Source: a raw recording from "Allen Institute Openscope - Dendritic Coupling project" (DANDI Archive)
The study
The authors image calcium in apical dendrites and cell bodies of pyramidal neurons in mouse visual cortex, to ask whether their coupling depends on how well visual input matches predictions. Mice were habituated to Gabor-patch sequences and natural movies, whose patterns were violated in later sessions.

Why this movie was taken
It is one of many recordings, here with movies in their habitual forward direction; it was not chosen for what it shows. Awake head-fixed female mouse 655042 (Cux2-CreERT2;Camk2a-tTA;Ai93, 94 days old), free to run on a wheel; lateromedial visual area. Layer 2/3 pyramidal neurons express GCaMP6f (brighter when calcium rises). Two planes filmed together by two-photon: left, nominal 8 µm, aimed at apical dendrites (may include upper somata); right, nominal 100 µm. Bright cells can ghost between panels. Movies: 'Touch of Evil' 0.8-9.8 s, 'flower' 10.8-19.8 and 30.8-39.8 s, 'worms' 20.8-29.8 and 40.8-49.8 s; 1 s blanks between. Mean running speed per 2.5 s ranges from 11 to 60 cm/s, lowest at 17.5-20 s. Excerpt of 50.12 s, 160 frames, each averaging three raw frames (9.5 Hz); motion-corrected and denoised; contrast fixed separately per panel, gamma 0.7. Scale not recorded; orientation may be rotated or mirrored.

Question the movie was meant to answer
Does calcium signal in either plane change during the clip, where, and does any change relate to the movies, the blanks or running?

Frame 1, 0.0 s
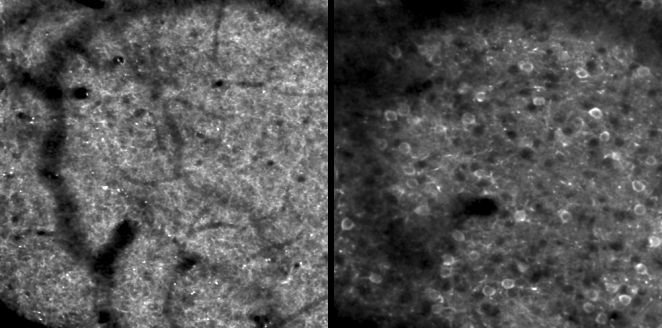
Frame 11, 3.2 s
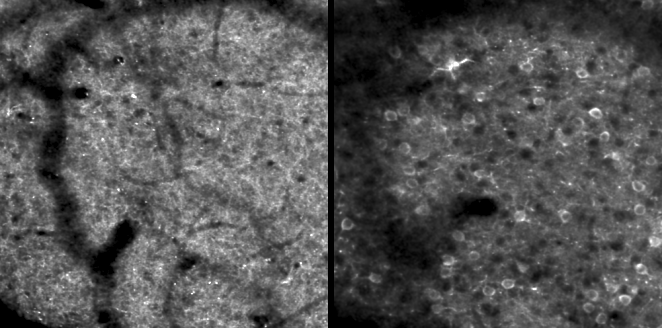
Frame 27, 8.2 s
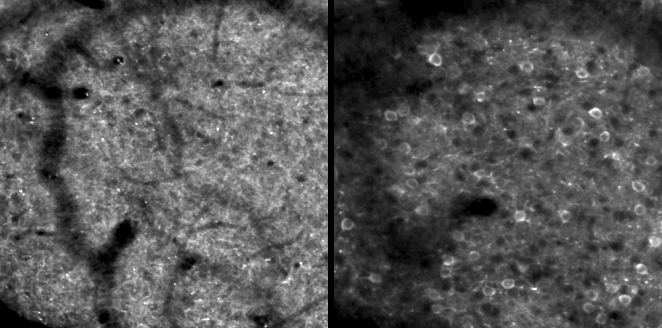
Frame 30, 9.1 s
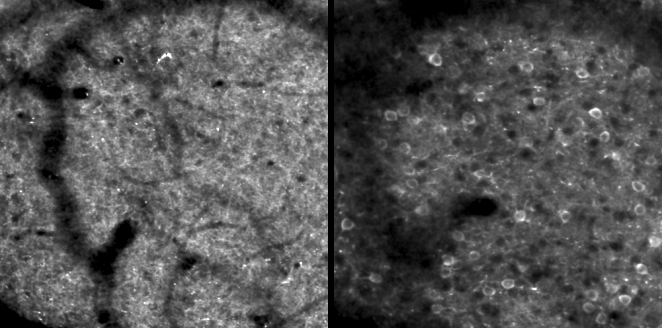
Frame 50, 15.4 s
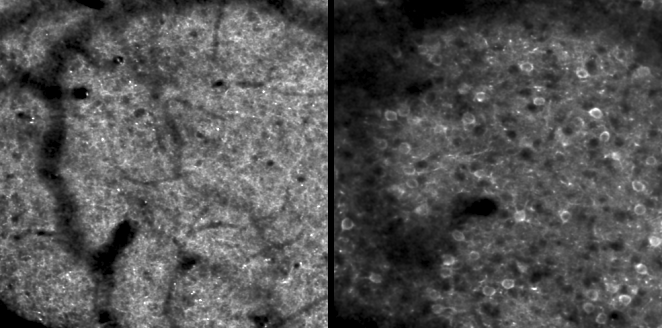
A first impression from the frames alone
Layer 2/3 firing order returns after 30 s although the listed movies differ. Seen: the same structures fire in the same order about 30.0-30.3 s apart (1.6/31.5, 3.2/33.4, 8.5/38.5, about 11/41, 11.7/41.9 and 16.4/46.4 s). By the notes' count, 12 of 14 sizeable deep events from the first 20 s recurred. Listed movies were 'Touch of Evil' then 'flower' in one span and 'flower' then 'worms' in the other, and the second 'flower' repeats none of the first one's sizeable events. Established: repeated natural movies evoke sparse, reliably timed episodes in mouse visual cortex. Inference: the clip behaves as A-B-C-A-B with three distinct clips, so the listed order may be wrong. Otherwise activity follows position in the learned cycle rather than the scene, which would be new and relevant to prediction. Running nearly repeated too, but 2.5 s averages cannot set sub-second timing.

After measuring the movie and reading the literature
Cells repeat firing order, contradicting listed movie order
In one recording, 29 of 54 calcium events in the deeper plane returned 30 seconds later within 0.4 seconds, although the film list says different clips were playing; the likeliest reason, not checked against the stimulus log, is that the list is wrong or shifted in time.

The decisive test, comparing the clip list with the stimulus log and photodiode, could not be run. The repeat is seen; its cause is inferred.

The repeat is strong. All eight named structures fire twice, 29.9-30.2 s apart, with similar sizes (by eye). In the deep plane, 29 of 54 events return within 0.4 s if the order is A-B-C-A-B (control 1.2), and only 4 of 54 by the listed order; shallow, 6 of 35 and 2 of 42. A-B-C-A-B fits at 0.69 and the list at -0.14; the same search at wrong lags reaches at most 0.44.

Could processing have made it? Averaging three frames blurs timing to about 0.3 s but cannot copy events across 30 s. No frames are duplicated, quiet-pixel residuals correlate only 0.07-0.10 at this lag, and 8 of 26 first-block events do not return. Denoising was the authors' and is not described here; bleeding across 30 s is unlikely. Excerpting, or the stimulus table, could however have attached the wrong clip names, and that is the explanation I favour.

Repeated films evoke sparse, well-timed episodes in mouse visual cortex (nearest paper, PMC8397750). In the same mouse four days later (rec_15984724), the same measurement agrees with the list: 22 of 60 same-clip events return, 8 of 148 different-clip. In stationary rec_15984050 the list fails, 1 of 55 against 20 of 262. An order with boundaries shifted from 0.7 to about 7.3 s gives 19 of 102 against 2 of 215, and its fit of 0.63 exceeds the null maximum of 0.30. That order was chosen on the same data, so the null, not the count, is the test. rec_15984122 cannot decide (1 of 68, 9 of 240). Gabor clip rec_15984218 shows no excess (12 of 442, control 11.9).

Against my reading: the main clip's boundary phase is undetermined, so I cannot say whether names or clock are wrong. Running also repeats (r=0.96, eight bins), and brain motion with it. These may drive a burst shared by blocks 2, 3 and 5, and an A-B-B-A-B order separates events well too (36 of 108, 4 of 160), although its overall fit is poorer (0.48). Motion regression leaves the repeat, but pupil was not available.

A learned position-in-cycle code is unlikely (3%): the listed orders share no cycle, and this mouse follows clip identity elsewhere. The biology is ordinary movie reliability. What remains is a warning, from two of four natural-movie clips, to check frame-to-stimulus alignment before relating these recordings to prediction.

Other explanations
1. Position in a learned movie cycle, not scene (3%). For: main clip, 1 of 4. Against: the four listed orders (TFWFW, TTWFT, WFTWF, FTFWW) share no cycle, though they may themselves be wrong; the same mouse follows clip identity in rec_15984724 (22/60 vs 8/148). Published: visual-cortical movie tuning persists when frames are scrambled (PMC10619982).

2. Running, arousal or brain movement as sole cause (5%). For: running r=0.96 at 30 s; dark-vessel trace r 0.74-0.84 between blocks 1 and 4. Against: different cells fire at different moments, within 0.2 s; recurrence survives linear regression of the vessel trace (deep 0.489, shallow 0.281); timed recurrence also in stationary rec_15984050. Untested: pupil, face, nonlinear motion. Running could itself be movie-evoked. It may explain the burst shared by blocks 2, 3, 5.

3. Spliced or copied frames (under 1%). Against: no duplicates; weak noise correlation; 8/26 block-1 events fail to return.

4. Two clips, A-B-B-A-B (10-15% within the main explanation). For: event matches 36/108 (2.8) same and 4/160 different, so pooled counts separate well; vessel traces of blocks 2, 3, 5 correlate 0.55-0.94. Against: r=0.48 against 0.69; first 5 s of block 3 hardly match block 2 (deep 0.010, z -0.2) or 5 (0.050, z 2.2).

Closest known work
Nearest: PMC8397750 (opened at passages). Same: repeated natural movie clips (Touch of Evil) evoke sparse episodes precise in time in awake mouse visual cortex under calcium imaging. Differs: V1, 30 s clip, weeks. What is left as new: only the mismatch between activity and this excerpt's clip list, a data-quality matter.

PMC10619982 (opened at passages): movie-fields in 97% of thalamo-cortical neurons, intact in immobile mice, surviving scrambling in visual cortex. Differs: electrophysiology.

PMC8856714 (opened at passages): Cux2/Ai93 GCaMP6f, L2/3 including LM, several movies, decoding far above chance. Closest in line, area and indicator.

PMC8397766 (opened at passages): reliability of movie responses in V1, drift over weeks.

PMC10860604 (not opened, abstract): pattern violations in somata and apical dendrites; Gabor stimuli.

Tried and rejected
- First event script failed on the deep plane; the rewrite stopped at the Gabor clips; an event-table script failed. The Gabor control was completed in a check: 12/442 against control 11.9 in rec_15984218; rec_15984748 gave no units.
- Ten-second high-pass filtering creates broad lag oscillations, so offset controls were used.
- Neuropil and dark-region traces as independent clip signatures: dominated by motion.
- Aligning running to brain motion to find a clock offset: inconclusive at 2.5 s bins.
- With merged units at the listed boundaries, rec_15984050 looked inconsistent: the shallow Flower1-Worms4 match fell from 10/31 to 1/13, because one coactive group supplied most of it. The shifted-boundary reading rests on 6/34 shallow and 13/68 deep merged events.
- In rec_15984122 a Touch3-Worms4 resemblance (3/11 and 3/9) contradicts its list, but the overall fit does not exceed the null; not used.
- One-block shift in the main clip: incompatible with A-B-C-A-B.

